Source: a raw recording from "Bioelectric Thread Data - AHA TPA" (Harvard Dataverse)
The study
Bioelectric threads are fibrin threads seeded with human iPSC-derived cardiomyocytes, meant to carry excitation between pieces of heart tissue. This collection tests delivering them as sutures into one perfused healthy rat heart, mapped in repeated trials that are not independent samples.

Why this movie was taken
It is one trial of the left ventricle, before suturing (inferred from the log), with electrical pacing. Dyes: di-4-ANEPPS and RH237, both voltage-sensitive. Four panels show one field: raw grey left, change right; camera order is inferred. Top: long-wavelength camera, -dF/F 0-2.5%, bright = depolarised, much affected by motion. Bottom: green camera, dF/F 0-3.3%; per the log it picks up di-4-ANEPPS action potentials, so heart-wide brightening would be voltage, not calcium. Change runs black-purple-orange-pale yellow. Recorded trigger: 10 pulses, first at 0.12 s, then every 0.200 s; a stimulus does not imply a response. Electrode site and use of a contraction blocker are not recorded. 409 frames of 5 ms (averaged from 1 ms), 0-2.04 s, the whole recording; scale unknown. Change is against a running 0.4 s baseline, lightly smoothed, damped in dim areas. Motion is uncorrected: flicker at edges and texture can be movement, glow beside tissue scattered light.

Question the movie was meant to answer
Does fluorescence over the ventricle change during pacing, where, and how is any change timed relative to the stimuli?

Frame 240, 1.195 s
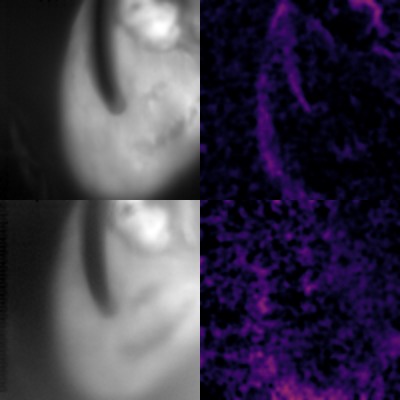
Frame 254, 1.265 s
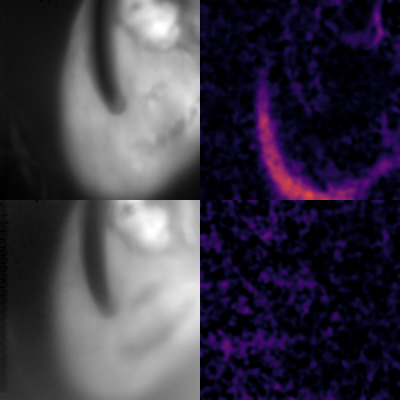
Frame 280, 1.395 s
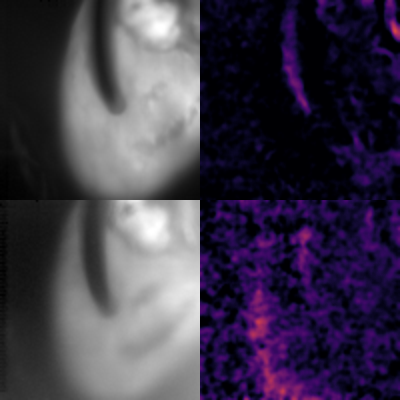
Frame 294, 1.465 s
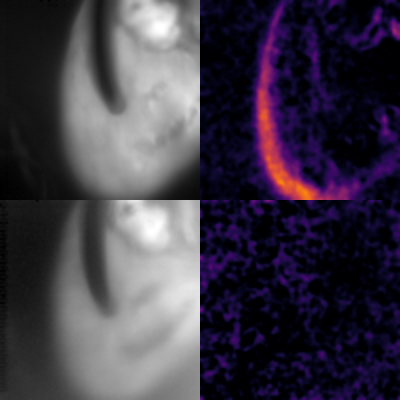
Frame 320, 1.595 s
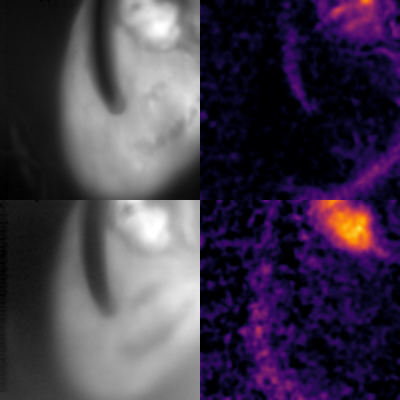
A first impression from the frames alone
One lobe event comes about 20 ms early and lights the whole lobe without the usual edge-first entry. Frames (from the notes): after the miss at pulse 6 the lobe fires at 1.375 s, 55 ms after pulse 7, almost all at once and with no leading patch at the ventricular edge. After the earlier miss at pulse 2, a similar pause (about 395 ms against 375 ms here) ended with the usual 75 ms delay and edge-first entry, so rest of the AV node alone does not explain the difference. Inference: (a) a sinus escape beat after overdrive suppression that pre-empted the retrograde impulse, since 375 ms exceeds the 275-315 ms unpaced cycle; (b) retrograde conduction by a faster nodal pathway with another atrial exit; (c) collision of a sinus wave with a retrograde one. The usual pattern returns on the next beat. The recording ends only about 240 ms after the last lobe event, too soon to show whether an escape would follow the miss at pulse 10.

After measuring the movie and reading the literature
The atrium probably fires its own beat during pacing
While the ventricle of a rat heart was being paced, the atrial-looking lobe lit up from the ventricle's edge about 75 ms after the pulse in six of seven responses, but once, after a skipped response, it lit up 20 ms sooner and all at once, as it does when the heart beats on its own, so this was probably one natural sinus beat slipping in.

The cause cannot be tested directly here: there is no atrial electrogram, no 1 ms map and no second paced movie, and the event occurred once among seven lobe responses in one heart.

The movie shows a rat left ventricle paced every 200 ms, with a bright lobe at its base. The lobe is probably atrium: in three unpaced recordings it fires 50-70 ms before the ventricle on 20 of 20 measured beats. During pacing the order reverses. The ventricle rises within about 13 ms of every pulse, and the lobe follows at 72-77 ms in six of seven responses, entered from its edge beside the ventricle. It fails after pulses 2, 6 and 10. Slightly lengthening delays before the failures suggest retrograde Wenckebach block in the AV node; that is inference.

The exception follows pulse 7. It comes at 52.6 ms and lacks the entry patch. In the raw panel the edge strip leads the lobe body by 2.9-7.3 ms in all six other events and lags by 1.3 ms in this one, so the change calculation did not create it. Nor is it motion: shifts are at most 0.02 px and the two raw cameras change in opposite directions. Averaging to 5 ms could hide a fast wave, but the event at the same frame phase, after pulse 8, still has its leading strip. A broader strip was less clear: it showed the lead in four of six and missed the events after pulses 4 and 8.

A sinus beat best explains the exception. In all 20 unpaced beats the ventricular edge of the lobe does not light first (at most 0.18 of peak, against 0.05 here). The 376 ms pause exceeds every unpaced cycle, 255-325 ms, so the sinus node had time to fire. A faster nodal route is less likely: after a longer pause of 395 ms conduction was only about 5 ms quicker and entered as usual. Collision inside the lobe is unlikely, because it had fired before retrograde entry was due.

Several results do not help. The 395 ms pause ended without a sinus beat, so escape time must vary. A centroid measure failed to separate unpaced from retrograde beats. In the latest unpaced movie some beats start on the left by up to 4.6 ms, which this one does not. The views differ between movies.

The dataset record mentions none of this. Rat sinus recovery times and isolated-heart Wenckebach measurements are published, and sinus beats entering gaps in retrograde conduction are textbook knowledge. What remains is one optical example, and a caution that a paced trial here can contain an unpaced atrial beat.

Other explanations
Faster retrograde pathway with another atrial exit, about 7%. For: 20 ms shorter, different entry, direction inside the lobe unresolved in p7. Against: not seen after the longer 395 ms pause; rest of the node shortens conduction by only about 5 ms (77 to 72 ms); p7 resembles unpaced beats.

Escape or ectopic beat from atrium or junction other than the sinus node, about 9%. For: p7's origin lies outside the resolved field. Against: resembles unpaced beats; same class of event as the main explanation.

Collision of two waves inside the lobe, about 2%. For: impulse 7 was under way. Against: the whole lobe including the edge strip had fired by about 54 ms, before the earliest edge entry otherwise seen (67 ms).

Late conduction of impulse 6 (253 ms) or nodal echo, about 1%. Against: no edge entry, no graded delay.

Motion, display or sampling artefact, about 1%. Against: present in the raw panel, no displacement, opposite sign in the two cameras. The 5 ms averaging can hide a fast wave, but the narrow strip leads in all six other events, including the one at the same frame phase.

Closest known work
Nearest opened: PMC11957991 (passages read), rats with implanted electrodes; corrected sinus node recovery time 20-23 ms at RR 169-182 ms, after 30 s atrial bursts. Same: rat sinus delay after overdrive. Differs: in vivo, atrial pacing, no map; the delay inferred here is about 66 ms on a 310 ms cycle, 1 event.

PMC4848716 (passages read): isolated rat hearts, Wenckebach cycle length with 2:1 AV block as endpoint. Antegrade; no optical atrial map.

PMC5120008 (passage read): human case in which retrograde conduction leaves the AV node refractory to an atrial impulse; different rhythm.

PMC4352155 and PMC10692861 (search openings only): human retrograde conduction with echo and capture; atrial fusion during ventricular pacing.

Left as new: only the optical example itself. Nine searches of open papers found no optical map of a single sinus capture within retrograde Wenckebach in rat; such captures are standard electrophysiology (established knowledge).

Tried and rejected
Planar fits to the activation maps: p7 direction ill-defined (r2 0.15-0.34), so no reversed wave is claimed. Centroid lag: does not separate unpaced from retrograde beats. Broad-strip lead test: 4 of 6 retrograde events only. Processing artefact: rejected by the raw panel. Frame phase: rejected by p7 against p8 on the narrow strip. Motion: rejected. Changed ventricular capture: rejected. AV node rest alone: rejected (p3 only about 5 ms faster after a longer pause). One script failed on import.

